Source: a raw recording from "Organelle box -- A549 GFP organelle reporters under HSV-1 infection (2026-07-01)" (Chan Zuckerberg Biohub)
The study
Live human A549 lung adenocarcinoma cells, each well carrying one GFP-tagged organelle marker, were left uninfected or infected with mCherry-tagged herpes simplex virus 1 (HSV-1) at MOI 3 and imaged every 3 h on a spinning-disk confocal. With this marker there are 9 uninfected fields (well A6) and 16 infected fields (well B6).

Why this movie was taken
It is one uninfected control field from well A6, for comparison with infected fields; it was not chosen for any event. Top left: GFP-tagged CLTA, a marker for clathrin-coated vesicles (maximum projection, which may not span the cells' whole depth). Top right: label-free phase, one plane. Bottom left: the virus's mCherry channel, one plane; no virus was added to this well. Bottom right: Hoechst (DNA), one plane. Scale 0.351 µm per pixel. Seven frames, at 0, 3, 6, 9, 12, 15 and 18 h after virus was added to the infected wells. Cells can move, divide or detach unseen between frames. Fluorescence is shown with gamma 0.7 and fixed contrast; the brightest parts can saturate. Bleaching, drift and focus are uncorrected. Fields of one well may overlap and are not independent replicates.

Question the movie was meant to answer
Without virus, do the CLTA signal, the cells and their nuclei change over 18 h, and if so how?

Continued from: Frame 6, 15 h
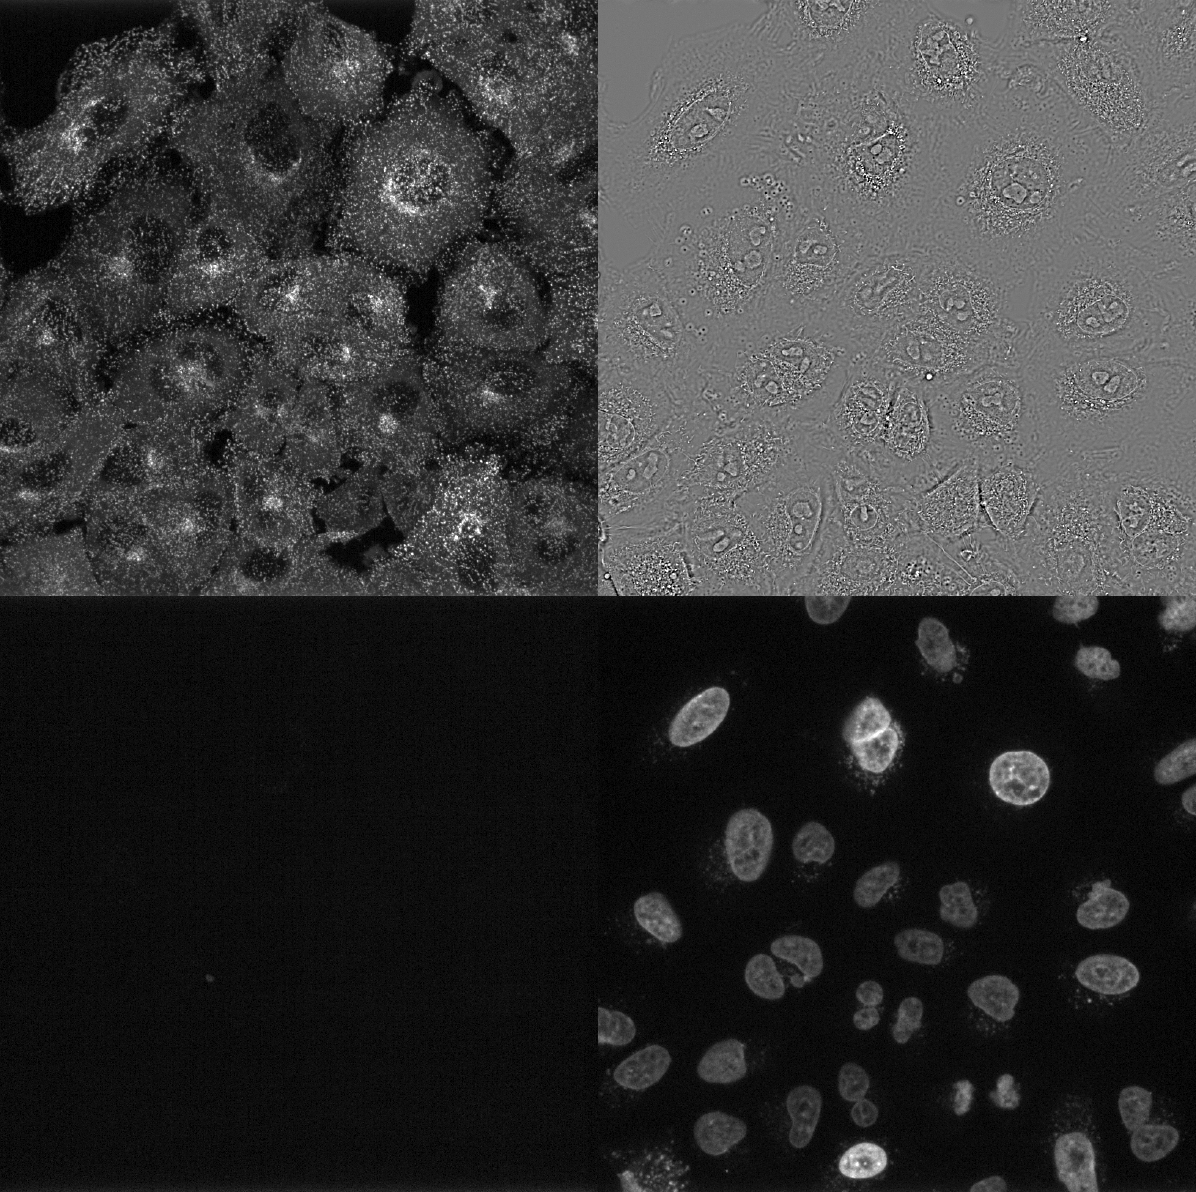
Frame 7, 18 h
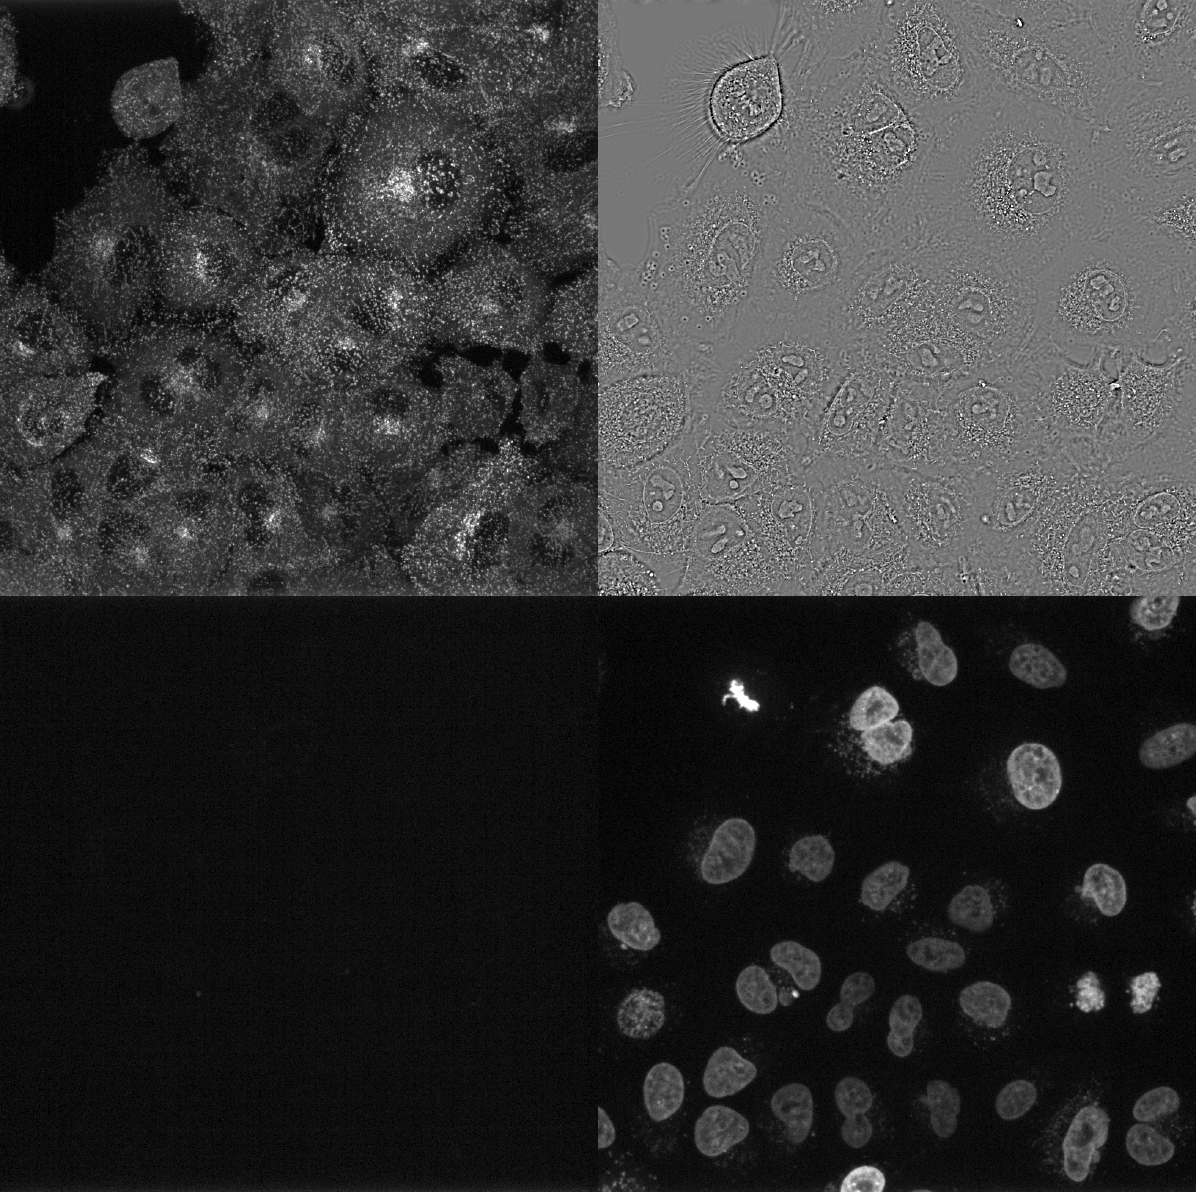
The sheet is still cycling at 18 h, with several mitotic stages visible at once. The elongated upper-left cell has rounded up, leaving radiating retraction fibers and reopening space around it. Its chromosomes form a compact, irregular mass with a projecting arm, fitting prometaphase or metaphase with incomplete alignment; CLTA is diffuse with fine puncta and no juxtanuclear cluster. At the left, a nucleus with granular chromatin and no clear nucleoli is probably in prophase. Bright CLTA patches there lie around the nucleus, fitting the Golgi spread around the nucleus in other human cells in late G2 or early prophase (PMC7290758).

At the right, two clumpy nuclei replace one oval nucleus, with a dense phase dot, probably a midbody, between the daughters. Their contraction probably opened the surrounding gaps. The compact lower pair from 15 h has respread with larger, dimmer nuclei showing nucleoli, supporting recent division; one is a smooth oval, but the other is irregular and lobed.

The two-lobed nucleus and its fragment persist around their CLTA cluster. Without virus, therefore, CLTA organization endures in interphase but changes with mitosis, while cells crowd and nuclei vary. mCherry remains essentially empty.

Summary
These A549 cells sort cargo through short-lived clathrin coats while they migrate and divide. CLTA marks puncta across each cell and a dense juxtanuclear cluster in most, probably trans-Golgi and recycling membranes. From 0 to 9 h, cells pushed out and withdrew protrusions, and one large cell moved about 15 µm per 3 h across the upper gap. By 15 h it had spread and nearly closed the gap. Divisions were inferred from paired nuclei at 6 and 9 h, then caught directly at 12 h as chromosome plates about 14 µm apart. By 15 h those daughters had interphase nuclei and CLTA clusters again. At 18 h a rounded cell held condensed chromosomes and diffuse CLTA, a second cell was probably in prophase, and a pair was finishing division. The rounded cell's retraction reopened space at the upper left even as the lower sheet crowded. CLTA-positive cells covered about 74% of the field at 0 h, 95% at 15 h and 92% at 18 h. Visible nuclei rose only from about 33 to 38, with cells also entering and leaving the field.

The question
Yes. The interphase CLTA pattern persists from 0 to 18 h, while individual cells lose and regain their cluster around mitosis (12, 15 and 18 h). Mean CLTA signal over cell-covered area falls only about 10%. Cells spread, move and become more crowded below. Nuclei shift, reshape and divide; lobed forms and DNA fragments are present from 0 h, so neither alone signals infection. Median nuclear Hoechst signal falls about 40%, also within large nuclei that did not divide before 18 h, so bleaching, dye loss or focus probably contributes. mCherry stays essentially empty throughout. Three other uninfected fields of this well also fill in and lose about 35–45% of Hoechst signal, with CLTA 3–17% lower. In the one infected field compared, cells instead contract to about 45% coverage, many lose a clear CLTA cluster, and mCherry rises from 9 h. Fields of one well are not independent replicates, and coat turnover is far faster than 3 h.

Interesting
1. Two presumed daughter pairs, first seen at 9 and 15 h, include two-part nuclei that remain at 18 h. In the later pair, separate-looking bodies at 15 h appear joined at 18 h. This could mean segregation errors or uneven envelope reassembly, perhaps worsened by Hoechst illumination, although lobed nuclei were already common at 0 h. Persistence is fairly sure, cause unsure. Test: H2B and lamin imaging every few minutes, with and without Hoechst.

2. One CLTA cluster sits among nuclear parts throughout: separate-looking bodies with fragments at 0 h, a V at 9–12 h, and two bodies again at 15–18 h. The cell may be binucleate, or its nucleus may be one deeply lobed body that turns through the imaging plane; centrosomal microtubules might be shaping it. The association is clear, causation a guess. Test: z-stacks with lamin and centrosome markers, and brief nocodazole treatment.

3. The gap-crossing cell keeps its CLTA cluster on the gap side of its nucleus (6–9 h) and still does after stopping (15–18 h). This may be migration polarity or chance; one cell gives low confidence. Test: track many cells with Golgi and centrosome markers.

